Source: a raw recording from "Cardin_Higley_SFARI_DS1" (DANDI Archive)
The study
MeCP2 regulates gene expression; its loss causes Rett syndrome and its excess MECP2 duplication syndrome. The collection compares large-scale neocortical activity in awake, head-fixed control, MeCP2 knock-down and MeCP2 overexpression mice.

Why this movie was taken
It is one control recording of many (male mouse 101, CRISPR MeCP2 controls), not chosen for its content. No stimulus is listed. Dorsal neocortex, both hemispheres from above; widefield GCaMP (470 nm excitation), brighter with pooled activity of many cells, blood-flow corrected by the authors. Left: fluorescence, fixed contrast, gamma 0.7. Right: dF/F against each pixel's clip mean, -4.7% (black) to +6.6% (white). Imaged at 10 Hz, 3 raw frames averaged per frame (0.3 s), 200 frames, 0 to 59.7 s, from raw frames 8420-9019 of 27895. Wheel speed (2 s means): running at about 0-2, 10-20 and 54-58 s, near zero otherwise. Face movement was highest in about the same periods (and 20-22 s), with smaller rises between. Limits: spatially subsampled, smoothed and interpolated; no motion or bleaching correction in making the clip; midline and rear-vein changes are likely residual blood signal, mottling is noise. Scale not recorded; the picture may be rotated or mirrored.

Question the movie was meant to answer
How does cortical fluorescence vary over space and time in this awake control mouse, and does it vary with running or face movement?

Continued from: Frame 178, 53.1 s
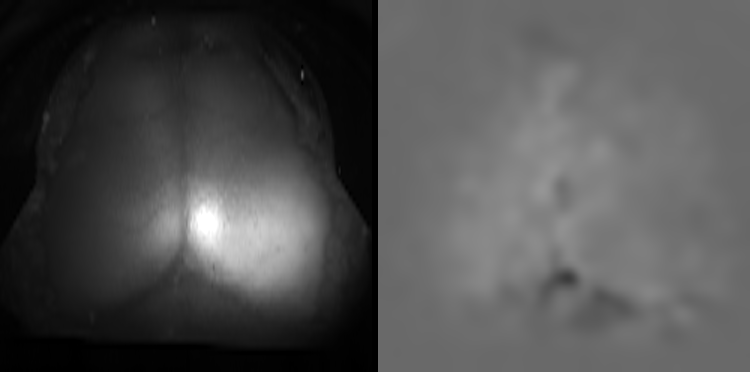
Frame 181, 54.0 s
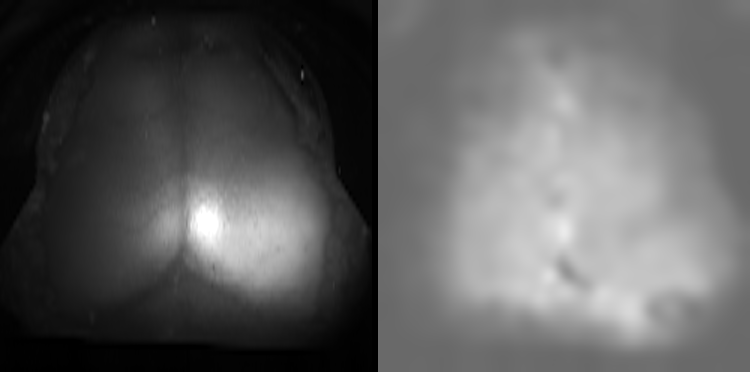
Both hemispheres climb into a strong, shared active state just as the third running bout begins, so the modest rise at 53.1 s was its onset. GCaMP signal increases in steps: by 53.4 s to about 2.5% in medial and central cortex and the dimmer hemisphere, by 53.7 s further in central and lateral posterior cortex of the brighter hemisphere while frontal cortex holds level, and by 54.0 s across nearly all dorsal cortex, with frontal areas lagging. Much of the rise is reached by 53.7 s, although mean wheel speed at 52–54 s is zero and face movement averages only 23. If the two records are well aligned, cortical activity therefore starts to climb at least half a second before running, which fits arousal or preparation rather than feedback from the moving limbs alone. Small body movements that turn no wheel remain possible.

The confluence flips between bright and dark patches, and brightening behind the transverse veins is not cortical, so venous signal contributes. Yet the cortical rise is similar on both sides and continues while the confluence darkens at 53.7 s, supporting a substantial neuronal contribution.

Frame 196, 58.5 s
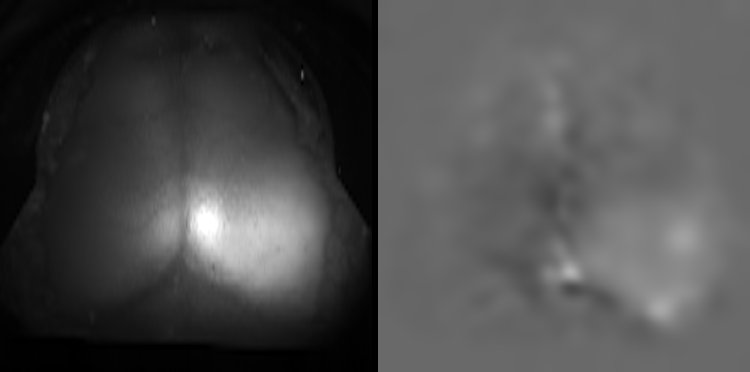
Both hemispheres stay raised through most of the third run, then quiet around its end, giving all three bouts a broad rise and fall. The GCaMP signal is high from 54.6 to 57.0 s, with a peak at 56.1 s, falls to about 1–3% above its clip average by 57.6 s, rebounds on both sides at 57.9 s, and then drops. By 58.5 s it is slightly low in medial cortex and much of the dimmer hemisphere. Loss of shared movement or arousal-related drive would fit, with calcium clearance shaping the fall; the rebound could be a last burst of movement.

The similarity between sides I noted at 54.0 s did not last: the dimmer hemisphere soon exceeds lateral cortex of the brighter one. Meanwhile the sinus and confluence brighten past the display limit, so residual blood signal probably inflates this plateau, and the confluence is still about 5% above average at 58.2 s, when medial cortex is near 1%.

Posterior lateral cortex of the brighter hemisphere falls more slowly, from 3.5% at 57.9 s to about 1.7% at 58.5 s, with a small focus, away from the sinus. This could be local activity, possibly visual, but the focus has no counterpart on the other side and its cause is uncertain.

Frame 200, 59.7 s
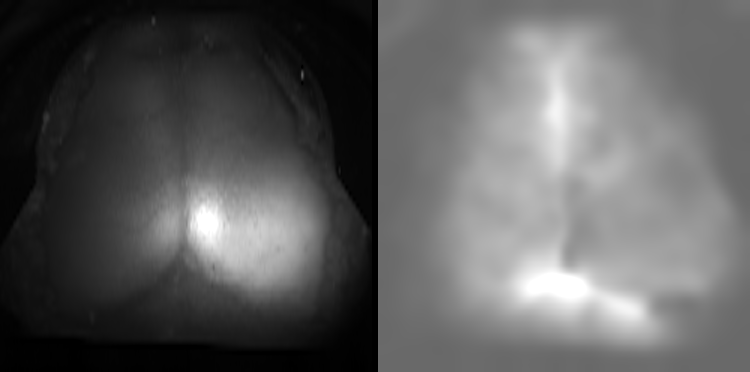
Both hemispheres jump together in the last 0.3 s, after the third run has all but stopped. GCaMP signal first sinks further in medial cortex and the dimmer hemisphere, lowest at 59.1 s, and returns close to its clip average by 59.4 s. By 59.7 s it is raised by about 2–3% across nearly all dorsal cortex. Wheel speed averages 1 cm/s and face movement is still moderately high at 58–60 s, so a brief face or body movement, or a burst of arousal, could recruit many areas this quickly.

Part of the jump is probably not neuronal. The anterior sinus brightens by about 4% and the confluence by more than 6%, past the display limit, and the rise spreads behind the transverse veins. The veins brighten in place, as if losing blood quickly, rather than as shifted edges. Lateral cortex of the brighter hemisphere, far from them, also rises by about 2%, so a neuronal contribution remains plausible; no later frame shows whether it lasts.

The lateral focus at 58.5 s fades by 59.1 s, consistent with brief local activity but not proof. Across the clip, broad rises accompany all three runs yet also occur with the wheel still, so running is associated with cortical activation but is not required.

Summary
The mouse's dorsal cortex shifts between broad, bilateral rises and lows, which fits arousal and movement-related inputs driving many areas together. GCaMP reports pooled calcium, so these changes suggest shared firing without identifying the cells or inputs. Both hemispheres brighten during the first run (0.3–1.2 s), then fall below their clip average by 3.9 s. They rise again at 10.5 s as the second run begins, surge unevenly (dips at 12.6 and 16.2 s), peak near 17.4 s, and are low by 21.3 s. Rest is mostly low with fluctuations, as at 36.9 s, but broad rises peak near 42.6 s, with the wheel still, and 44.4–45.0 s, with slight wheel movement, and a weaker one at 51.3 s. The third run is preceded by a rise from 53.1 s and brings a plateau to 57.0 s, a rebound at 57.9 s, a low at 59.1 s and a final jump at 59.7 s. The sinus and venous confluence often change more than cortex, and mostly in place, so residual blood signal probably contributes, especially medially and in the dimmer hemisphere. In other mice, large draining veins lose haemoglobin at locomotion onset (PMC11931294), which would brighten them as seen here.

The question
The movie answers this partly. Fluorescence varies mainly as broad bilateral swings, with smaller regional differences, and is higher in running by about 2% in lateral cortex of the brighter hemisphere and 5% in posterior cortex of the dimmer one. Over 2 s periods, it follows wheel speed and face movement about equally well (correlations near 0.8–0.9), but the two overlap and the veins follow them too. In the 19 periods with the wheel still, face movement is moderately related to central and posterior lateral cortex of the brighter hemisphere (about 0.5), less to the dimmer posterior cortex (0.3). The link is loose within a run, since lateral cortex of the brighter hemisphere returns to average by 12.3 s while running continues. Three bouts in one control recording say nothing about MeCP2's effect.

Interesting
First, two broad rises about two seconds apart (42.6 and 44.4–45.0 s) could reflect repeated brief arousal or small movements. I am moderately sure they are partly neuronal, since cortex is high while the confluence is near average (42.6, 44.4 s) and the fractional rise is about 3% in both hemispheres despite a fourfold difference in brightness. Pupil and whisker video at frame rate, with acetylcholine or noradrenaline sensors, could test this.

Second, much of the third run's cortical rise is reached by 53.7 s, although mean wheel speed is zero until 54 s. Cortex may be recruited before locomotion, as cholinergic and noradrenergic axons are in other mice (PMC10238096). Confidence is moderate, for one onset. Aligning many onsets to the unaveraged wheel trace would test it.

Third, the confluence outlasts cortex by about a second after the first two runs, and darkens slowly in the long rest, as if veins empty in running and refill afterwards. The lag is clear, its cause is not. Inspecting haemodynamic reflectance, and repeating in mice expressing calcium-insensitive GFP, could separate this from firing.

